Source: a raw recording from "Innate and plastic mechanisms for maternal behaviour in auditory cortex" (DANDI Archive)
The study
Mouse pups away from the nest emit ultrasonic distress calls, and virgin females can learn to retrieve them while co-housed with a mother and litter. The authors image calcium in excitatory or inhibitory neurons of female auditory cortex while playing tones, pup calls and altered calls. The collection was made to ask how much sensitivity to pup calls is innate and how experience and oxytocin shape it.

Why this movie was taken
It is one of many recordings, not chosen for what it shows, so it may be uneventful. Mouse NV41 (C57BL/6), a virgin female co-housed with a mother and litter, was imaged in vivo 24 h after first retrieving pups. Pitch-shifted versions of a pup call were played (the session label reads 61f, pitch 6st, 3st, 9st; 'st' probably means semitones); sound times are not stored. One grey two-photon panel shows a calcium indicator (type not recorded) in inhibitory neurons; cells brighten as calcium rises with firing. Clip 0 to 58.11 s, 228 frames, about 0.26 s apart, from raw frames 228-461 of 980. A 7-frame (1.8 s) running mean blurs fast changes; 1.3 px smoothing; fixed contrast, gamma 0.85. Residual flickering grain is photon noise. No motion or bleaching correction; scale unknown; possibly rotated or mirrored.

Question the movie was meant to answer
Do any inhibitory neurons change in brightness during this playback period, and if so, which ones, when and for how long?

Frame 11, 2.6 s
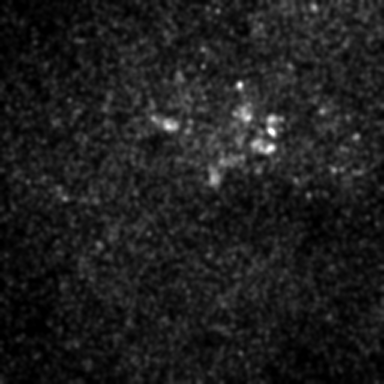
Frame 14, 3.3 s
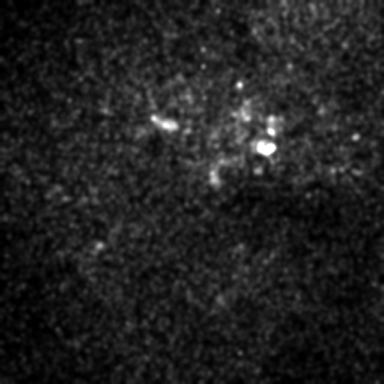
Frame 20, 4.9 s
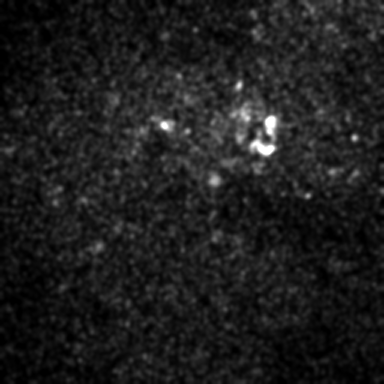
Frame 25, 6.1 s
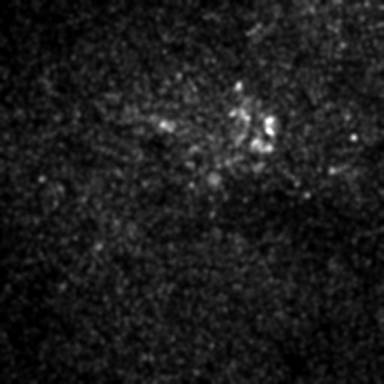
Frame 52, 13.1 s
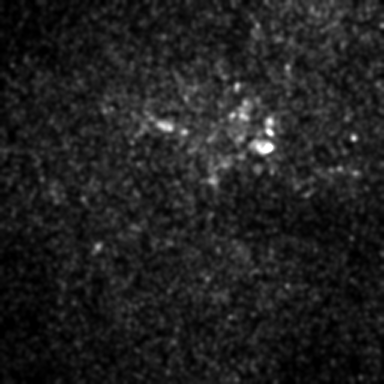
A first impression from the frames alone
Inhibitory tissue brightens together about every 10 s, six times in a row. Seen: shared rises near 4, 14, 24, 34, 44.5 and 54 s, each lasting about 2-3 s and including tissue far from the cluster. Known: bulk neurite signal reflects summed activity of many processes. Inference: such regularity suggests an external pacemaker, most simply playback, although sound-evoked arousal or twitching, or an internal rhythm, would also fit. Refocusing of a few structures would not readily lift the whole field and drop it again on schedule.

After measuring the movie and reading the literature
Sound playback probably paces repeated brightening of inhibitory tissue
In one mouse hearing pitch-shifted pup calls, labelled inhibitory tissue brightened at six of six expected moments 40 camera frames (10.2 s) apart, four times strongly, and five recordings from other mice lean the same way on the same frame clock, so the playback schedule is very probably the pacemaker, although no sound log was available to prove it.

The first reader saw inhibitory tissue brighten together about every 10 s and suspected playback. Missing first: there is no sound log, no silent recording and no behaviour trace here, so cause is inferred.

Seen. Dim tissue outside the bright cluster rises at 6 of 6 moments spaced 40 raw frames (10.24 s) apart, near 4, 14, 24, 34, 44.5 and 54-57 s. Four are strong (z 5.1-9.7), the third is small (2.5) and the sixth is broad and fits poorly (3.2). The first five last 1.6-2.1 s as displayed, probably about 1.5 s before smoothing. It is not the whole field: the upper half rises 12-18 %, the lower half 4-7 %, and the darkest pixels not at all. It looks like diffuse glow more than resolved processes.

Could the recording or processing make it? The 7-frame mean widens each rise, but smoothed noise never gave this periodicity in 3,000 runs, and clip-start grids score lower in every movie. Registration leaves the trace unchanged. Sharpness does not drop, while a 1-pixel synthetic blur would show; a smaller depth shift is not excluded, and one landmark dimmed 14 %. Scatter from the cluster is unlikely, since percent rise does not fall with distance across the upper field.

What sets the beat. Rises begin near multiples of 40 counted from the start of the raw recording. Five of 5 recordings from other mice lean the same way, three call movies on 40 frames and two tone movies on 20; 4 of 5 reach p < 0.05, combined 4e-6. Against this, 8 of 37 on-grid trials there are negative, other5 is p = 0.08, and in three of the five another period scores slightly higher. The tone grid was partly post hoc. Even so, a brain rhythm has no reason to share frame-number phase across mice, and the stimulus schedule is very probably the pacemaker.

Untested. Whether the rise is direct auditory drive or partly sound-evoked twitch or arousal (PMC13326863) is open; image shifts track brightness weakly in three other movies. Pitch dependence cannot be tested.

Novelty. The record describes inhibitory responses to calls; the paper could not be opened. Stimulus-locked neuropil is established in mouse V1 (PMC5519560). What is left is an expected response in a new setting, plus a probable way to recover trial onsets (frame 40k) in the call recordings.

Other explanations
(1) Internal ~0.1 Hz rhythm: would not share a frame-number phase across mice; about 3 %. (2) Lateral motion: registration leaves the trace unchanged (r = 0.997), shifts of about 2 px fall off the grid; under 3 %. (3) Axial refocusing: sharpness is unrelated (r = 0.03), 1.02 of baseline during events, while synthetic blur of 1 px lowers it to 0.83, a positive control. But 0.5 px blur (0.96) lies within baseline scatter (cv 0.06), one of four landmarks dimmed 14 % and one brightened (206 to 314), so a small depth shift is not excluded; about 5 % as main cause. Lateral/axial movement also tracks the signal weakly in other2, other3 and other5 (r = 0.38, 0.27, 0.29 with shift size), which speaks for some sound-evoked movement there. (4) Stray light or pickup: the dimmest pixels do not rise and the rise scales with brightness; about 2 %. (5) Scatter from the bright cluster: percent rise does not fall with distance in the upper field (11.8 % at 20-50 px, 17.7 % at 120-160, 15.6 % at 160-200), and cluster-to-far ratio varies between events (81/23, 60/20, 37/10, 97/20, 96/13, 9/9); about 4 % as main cause. Glow from active tissue above or below focus is not separable from local neuropil. (6) Sound-evoked twitch or arousal as the main driver: plausible from PMC13326863; about 15 %, untested. (7) Processing or excerpting: a box-7 mean of noise does not give the period. Clips start at different phases (raw start mod 40 = 28, 6, 0, 36, 8, 7) and clip-start grids score lower in all six, negative in four, so excerpting did not create the beat. The running mean does widen and delay-blur each rise.

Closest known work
Nearest opened: PMC5519560 (passages), mouse V1 neuropil responds to stimuli more reliably than cells and is coherent over at least 200 um. Same in kind: reliable stimulus-locked neuropil. Differs: vision, neuropil not restricted to inhibitory cells. What is left as new is only the setting: inhibitory-labelled auditory cortex during pitch-shifted pup calls, one mouse, six trials. PMC13326863 (passages): tones trigger whisking and subtle twitches that auditory cortex neurons reflect; differs in tracking movement and using no pup calls. PMC6544434 (passages): sound-driven inhibitory neurons, but in V1. PMC4460767 (listing only, a check, not opened): VIP responses in A1. PMC8387235 (term search, no match): same co-housing paradigm, PVN.

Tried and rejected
Lateral registration as cause (rejected). Focus by sharpness with synthetic-blur positive control (changes of about 1 px blur excluded, smaller not). Stray light (rejected). Cluster scatter by distance (not supported). Smoothing and excerpting as source of the beat (rejected). Free period-and-phase fits in other3 and other5 are too flat to fix a period alone. The 20-frame tone grid was suggested by recording length and visible in the traces when tested, so it is partly post hoc, and 40 scores as well in other2. The circular-shift null is coarse; the main movie's own p is 0.014 because its periodic trace matches shifted copies of itself. Naming the pitch of each rise: not possible.

